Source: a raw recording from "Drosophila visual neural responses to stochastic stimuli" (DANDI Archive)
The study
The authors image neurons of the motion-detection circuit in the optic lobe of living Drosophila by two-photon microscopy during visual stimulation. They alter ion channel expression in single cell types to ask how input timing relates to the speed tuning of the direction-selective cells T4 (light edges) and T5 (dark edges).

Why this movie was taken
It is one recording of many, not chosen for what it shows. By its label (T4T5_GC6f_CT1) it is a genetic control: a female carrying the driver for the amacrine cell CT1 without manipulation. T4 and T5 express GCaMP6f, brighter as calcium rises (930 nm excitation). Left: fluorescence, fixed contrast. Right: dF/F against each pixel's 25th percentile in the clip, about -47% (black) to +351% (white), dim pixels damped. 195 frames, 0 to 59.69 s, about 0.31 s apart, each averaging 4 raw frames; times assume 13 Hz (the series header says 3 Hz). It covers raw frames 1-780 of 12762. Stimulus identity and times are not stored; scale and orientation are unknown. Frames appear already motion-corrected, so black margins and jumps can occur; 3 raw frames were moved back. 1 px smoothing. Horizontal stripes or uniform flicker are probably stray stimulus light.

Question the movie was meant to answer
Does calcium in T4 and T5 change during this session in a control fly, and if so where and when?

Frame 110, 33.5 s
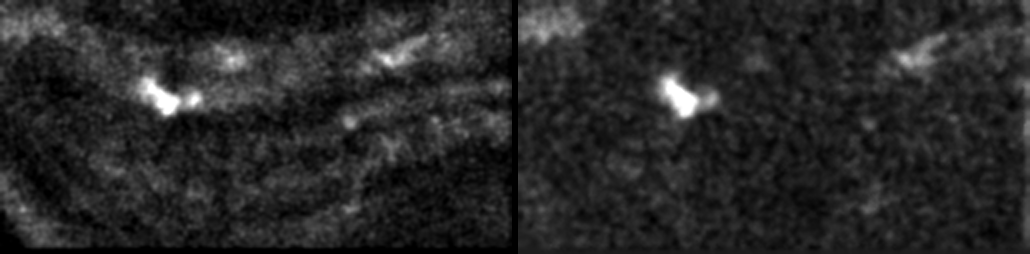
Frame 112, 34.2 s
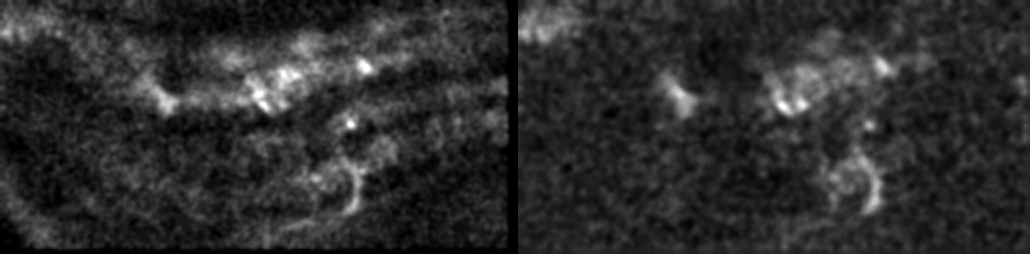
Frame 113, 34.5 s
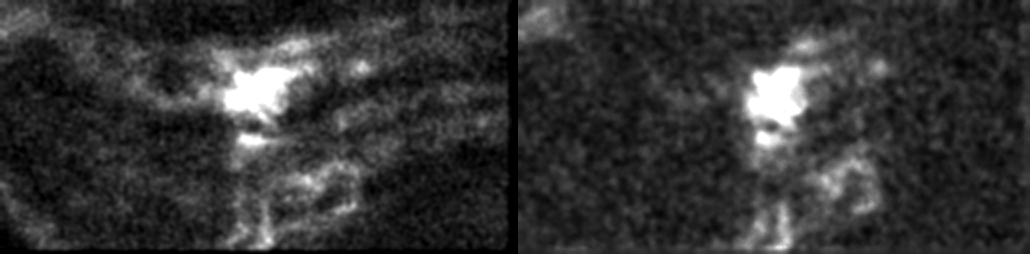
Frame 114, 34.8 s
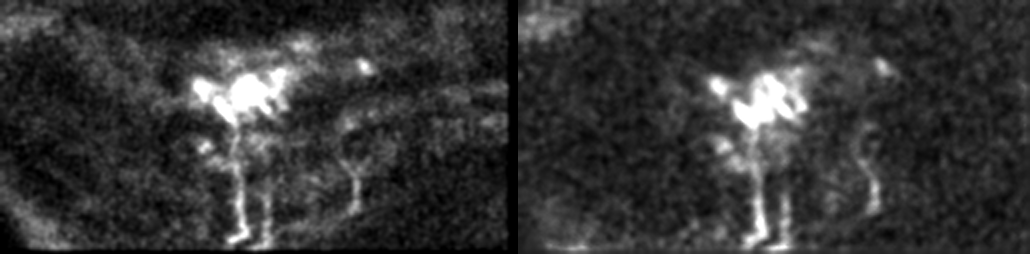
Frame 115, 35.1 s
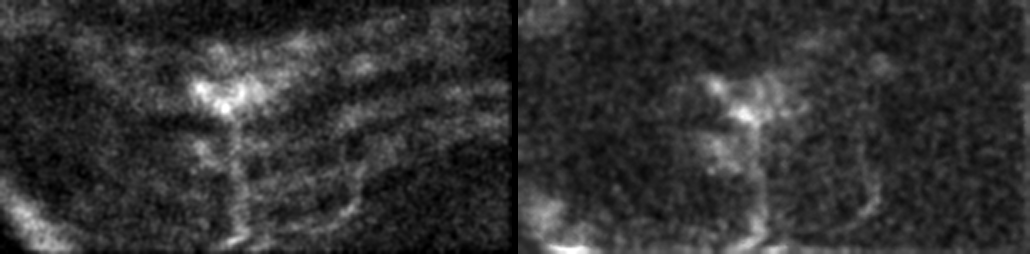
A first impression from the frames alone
T4/T5 activity travels along two depths in the same direction over about three seconds. Seen: at 33.5-33.8 s an elongated patch is active toward one side of the uppermost band. At 34.2 s activity lies in a stretch nearer the middle, at 34.5-34.8 s in the saturating central cluster, and at 35.1 s in its far-side remnant. By the notes, a pair at the opposite end rises at 36.6 s. The spots and tufts beneath the band shift the same way, from below the first patch at 33.5-34.2 s to below the far flank of the cluster at 34.8-35.1 s. The earlier notes describe these as separate flares and do not track a path. Established: T4/T5 axon terminals are arranged retinotopically in the lobula plate. Inference: a local feature may sweep the visual field and drive neighbouring columns in turn, at two depths together. The intense inner-edge cluster at 33.5 s is already ahead of this path and the outer cluster is active throughout, so more than one feature or a broad pattern would be needed.

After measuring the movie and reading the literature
Nerve activity sweeps across a fly's motion map
In a fly's motion-sensing brain region one patch of activity ran across the map of the visual field in about two seconds, and all four other unmanipulated flies checked showed sweeps at about the same clock time, so it most likely follows an edge moving across the screen, although the stimulus log is missing.

What could not be tested comes first. The stimulus log, receptive fields and 13 Hz frames are not available, so an edge as the cause is inferred. The order within this fly also depends on leaving out a fixed cluster: over the whole inner sublayer there is none (rho 0.14, p 0.66), and pooled over all bands none.

T4 and T5 terminals form a map of visual space. Right of x94 in the inner sublayer, activity peaks at x202 in frame 110, x157-172 in frame 112, x127-142 in frame 113 and x97-112 in frame 114 (rho -0.89, p 0.0006). One connected patch travels 64 px without turning back, with registration error below 2 px. Deeper bands shift the same way, but not significantly alone. Travel lasts 1.5-2 s rather than three. Of two large patches here, one travels; the other, at x80, stays still.

Other flies decide the matter. In 4 of 4 other controls a sweep occurs in the same window, though a stricter detector finds it in only 3 of 4 at the middle threshold. In the same 4, across thresholds, an earlier sweep runs roughly the other way (cosines -0.62 to -1.00); the main movie lacks a detectable one. All six recordings share one course of background light. Taking light transitions only from the dim Mi4-TNT fly, 15 of 18 travelling patches in five controls fall within them, against 27 of 71 others (Fisher p 0.001; per-fly shift p 0.004). The stricter shift, moving all flies together, is not significant (p 0.12; 0.08-0.20 across thresholds), because flies on one clock give few independent events. A few patches move otherwise than the main sweep.

The best reading, about 88%, is a moving edge, probably bright, exciting T4 columns in turn, with a second front or scattered receptive fields explaining fixed clusters. Polarity, T4 identity and layer names are inferred. Spontaneous waves, chance order and image movement fit the repetition poorly. This is one plane; averaging four raw frames blurs timing but cannot create the order, and the excerpt allows one presentation per condition.

The nearest paper opened, PMC8769539, mapped edge responses and receptive fields of T4/T5 terminals; another laboratory begins every T4/T5 recording with moving edges, and layer directions are established. The source paper could not be opened. This is expected physiology shown clearly, not a discovery. The claim covers five control flies and no manipulated ones.

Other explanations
1. A different moving stimulus (small object, bar, repeated edges), or a flash with position-dependent delay: about 7%. For: only part of the band responds; fixed clusters elsewhere. Against: brightness stays stepped for about 30 frames; reversal in 4 of 4 other controls.
2. Spontaneous wave or spread through tissue: about 2%. Against: same window in 4 of 4 other controls. For: the common-shift test is not significant.
3. Separate flares in chance order: about 2%. For: rho 0.14 when the whole sublayer is used. Against: single tracked component, repetition.
4. Motion or focus artefact: under 1%. Shift at most 1.8 px, single neurites resolved.
5. Stray light scanning with the raster: under 1%. Light rises over the whole image, while the sweep is limited to terminals and axons.
Projection, averaging, excerpting: this is one plane, no projection. Averaging 4 raw frames blurs time to 0.31 s and could hide simultaneous starts or make jumps look smooth, but cannot create order over five frames. The 60 s excerpt limits us to one presentation per direction and polarity. dF/F scaling does not matter: order is seen in the fluorescence panel.

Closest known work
Nearest: PMC8769539 (Henning et al. 2022; passages opened). Same: GCaMP6f in T4/T5 axon terminals, ON and OFF edges at 20 degrees/s, mapped receptive-field centres, retinotopic organisation. Different: tuning maps; no frame-by-frame sweep in the passages read. Left as new: nothing in principle, only a visible example.
PMC13211874 (passages opened): another laboratory always starts T4/T5 recordings with edges in four directions and clusters pixels by position and response timing.
PMC7069908 (review, passages opened): T4 prefers ON, T5 OFF edges; layers encode different directions, adjacent layers opposite.
PMC5047565 (passages opened): topographic terminal responses to gratings.
PMC6797552 (passages opened): anatomical retinotopy.
PMC10673857 (passages opened) and PMC8371135 (opened, no match): not closer.

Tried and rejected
Whole inner sublayer from x40: rho 0.14, p 0.66. Pooled blocks in main: rho -0.11, p 0.23; pooled blocks in the others mixed. An earlier version of this report said every travelling component lay at a transition; those windows had been drawn after seeing the components, and the independent test gives 15 of 18. A clear opposite sweep in the main movie was rejected: the detector finds none. Frame 120 as end of path was rejected.

